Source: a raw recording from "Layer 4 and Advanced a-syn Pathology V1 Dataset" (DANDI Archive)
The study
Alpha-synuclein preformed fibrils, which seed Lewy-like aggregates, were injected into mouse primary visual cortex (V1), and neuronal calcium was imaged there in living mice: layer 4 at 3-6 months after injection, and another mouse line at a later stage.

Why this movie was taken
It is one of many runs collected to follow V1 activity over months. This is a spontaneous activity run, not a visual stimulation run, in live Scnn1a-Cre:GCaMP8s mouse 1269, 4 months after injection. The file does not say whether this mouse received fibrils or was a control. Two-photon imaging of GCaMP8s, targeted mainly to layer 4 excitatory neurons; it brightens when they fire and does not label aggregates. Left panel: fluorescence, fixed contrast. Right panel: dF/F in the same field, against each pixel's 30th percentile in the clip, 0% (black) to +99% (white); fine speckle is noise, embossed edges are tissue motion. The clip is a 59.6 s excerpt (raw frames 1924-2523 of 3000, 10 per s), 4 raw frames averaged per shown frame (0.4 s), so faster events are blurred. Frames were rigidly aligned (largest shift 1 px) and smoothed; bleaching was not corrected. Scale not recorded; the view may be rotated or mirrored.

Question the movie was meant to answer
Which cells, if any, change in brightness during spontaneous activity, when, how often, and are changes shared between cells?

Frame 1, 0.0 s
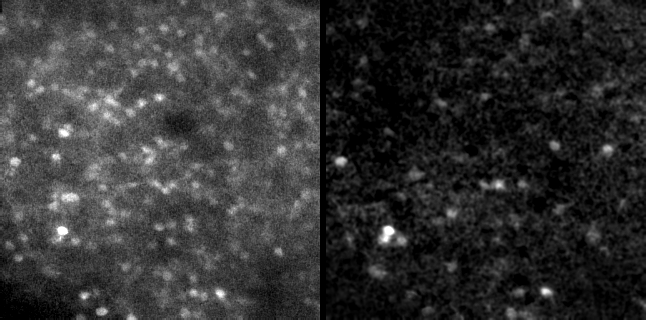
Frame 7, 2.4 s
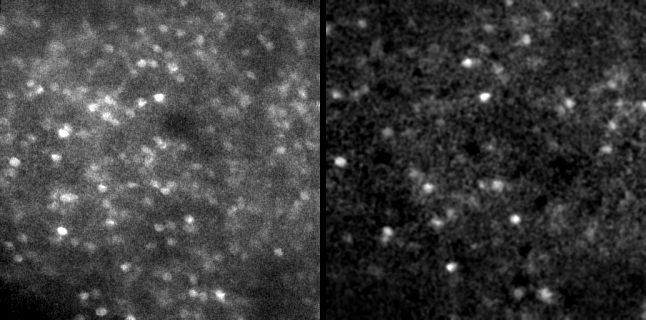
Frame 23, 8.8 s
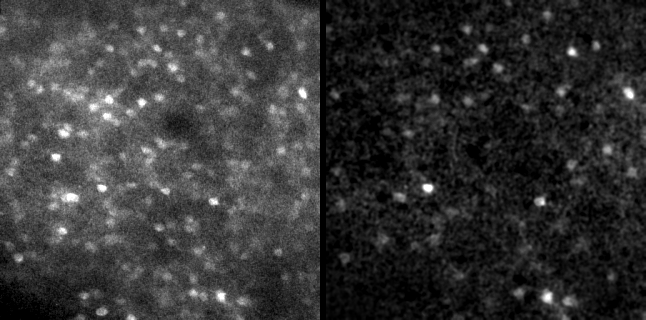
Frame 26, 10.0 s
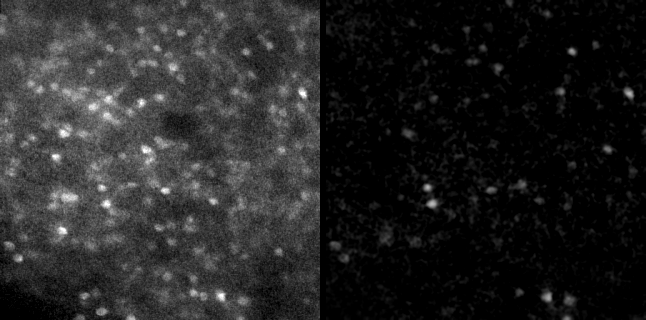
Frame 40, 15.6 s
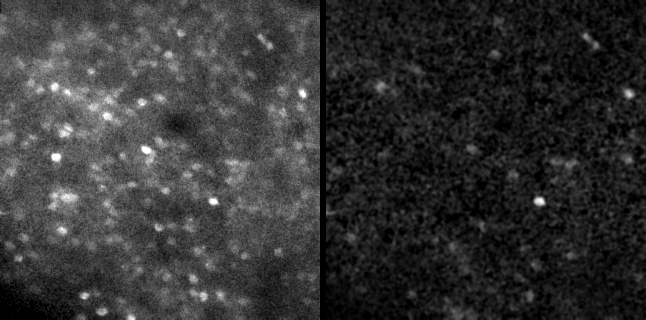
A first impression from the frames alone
A single broad active spell with cell-specific peak times and a joint decline lasting about 5 s. Seen: dozens of somata rise between 2.4 and 3.6 s, peak at different times, and fall together from 8 to about 13 s; nothing comparable follows. Known: GCaMP8s decays much faster than this after isolated spikes, so the decline needs tapering firing or another cause. Inference: a transient network or arousal state, perhaps with slow withdrawal of drive. The joint fall together with the opposite change in other somata leaves axial drift a serious rival.

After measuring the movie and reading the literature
One group of neurons fires, then falls quiet
In the first ten seconds of this clip 42 of 180 measured nerve cells in a mouse's visual cortex were brighter together and then dimmed, more likely because a temporary group of cells fired than because the tissue drifted, although drift could not be tested directly.

Axial drift, the most serious rival, could not be tested directly: there is no reference stack, and no pupil or running record. What follows is therefore a judgement from indirect tests.

The observation holds. Of 180 somata, 42 were clearly brighter at 2.4-8.8 s than later, against a random-shift 99.9th percentile of 23, and nothing of similar size follows in this clip. Two details soften. The spell was under way when the clip began: eight cells were already above half-maximum, and only about a dozen rose at 2.4-3.6 s. The joint decline is partly a spread of individual ends, about 32 of 42 between 6.4 and 10.8 s.

The decline needs no special cause. The indicator decays faster by itself, but single-cell falls here have the same median, 3.6 s, as 49 later events in the recording. Tapering firing would suffice (inference).

I favour firing, at about 75%. Drift along one axis should move brightening and dimming cells on one schedule. The bright group doubled while the dim group stayed flat, and it had mostly fallen before the dim group recovered; half-times were 9.6 and 12.0 s, whereas three simple simulated drifts gave equal ones. Footprints kept width and position. Against this, fewer cells than usual stayed unchanged in the spell (56 of 180, against 106-130 in later windows), texture outside somata also changed, some resting floors shifted, and one shared component carries 87% of the bright cells' variance. Peak order repeats between odd and even frames, but drift through cells at different depths could also order peaks. Some drift mixed with firing is quite possible.

The number of dim cells exceeds chance only after neuropil subtraction, so active suppression is not shown. The remaining cells were not more active in the spell, which argues against uniform gain. What drove it is untested.

Processing: the spell is in the left fluorescence panel, so the dF/F baseline did not create it. Averaging four frames blurs fast events and lengthens falls somewhat, equally for later events. Excerpting hides the onset and the other 2400 raw frames, so "single" applies to 60 s only. Rigid alignment cannot correct axial motion, and a brief shared dip near 5 s is probably motion.

Three of four other movies only just exceed their null. No source paper was found; the record is silent. The nearest opened paper reports spontaneous ensembles in layer 2/3; this adds one example in a layer 4-targeted line, treatment unknown, and says nothing about alpha-synuclein.

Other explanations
1. Axial drift as main cause: about 20%. Evidence for and against above. No reference stack; a mixture of firing and small drift is quite possible.
2. Drivers of a real ensemble, all untested: arousal or running, gaze shift or light change, or intrinsic dynamics. Arousal as uniform gain over the field is disfavoured because the rest of the cells did not rise.
3. Abnormally slow calcium clearance or indicator decay: <5%; falls match later events in the clip.
4. Fibril pathology as cause: <5% on this evidence; treatment unknown, no identified control.
5. Neuropil or global brightness: <5% for the up cells (exceed null with and without subtraction). For the down cells it is serious: their excess disappears without subtraction.
6. Processing: see full report.

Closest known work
Nearest: PMC8376248 (passages opened): spontaneous ensembles in awake mouse visual cortex layer 2/3; a figure caption shows neurons correlated positively and negatively with locomotion. Same: spontaneous co-activity. Differs: layer 2/3, GCaMP6, many sessions, locomotion recorded. Left as new: only one further example, in a layer 4-targeted line.
PMC11015011 (passages opened): ensembles pair co-active with inactivated cells. Differs: visually evoked, sub-second peak, many repeats; suppression not shown here.
PMC5030095 (passages opened): locomotion modulation in V1 layers 2/3 and 4, context-dependent. Differs: running recorded, class averages.
PMC8643497 (passages opened): striatal fibrils raise spontaneous activity and synchrony in somatosensory layer 2/3 at 9 months. Differs: area, layer, seeding.
PMC10060165 (passages opened): jGCaMP8 kinetics; sub-second half-decay in fly visual responses.
PMC7318612 (not opened; abstract): axial correction with a reference volume, absent here.

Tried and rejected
- Mirror-image change of up and down cells: looked so in first averages; finer binning shows different timing.
- Unusually slow decline: rejected.
- Multiple peaks per cell as proof of firing: rejected; 12 of 42 cells, dips mostly shared near 5 s.
- Spatial clustering of up cells: none (151 px, null 135-166).
- Recurrence of the up group after 16 s: mean never above 0.09 vs 0.39.
- Same field in two other runs of this mouse: not found; a first attempt errored.
- Down-cell count as suppression: dependent on neuropil subtraction, another window reached 20.
- Down cells returning to the early floor later (22 of 22): minima of noisy traces, and their group mean never fell below -0.10 again; weak.

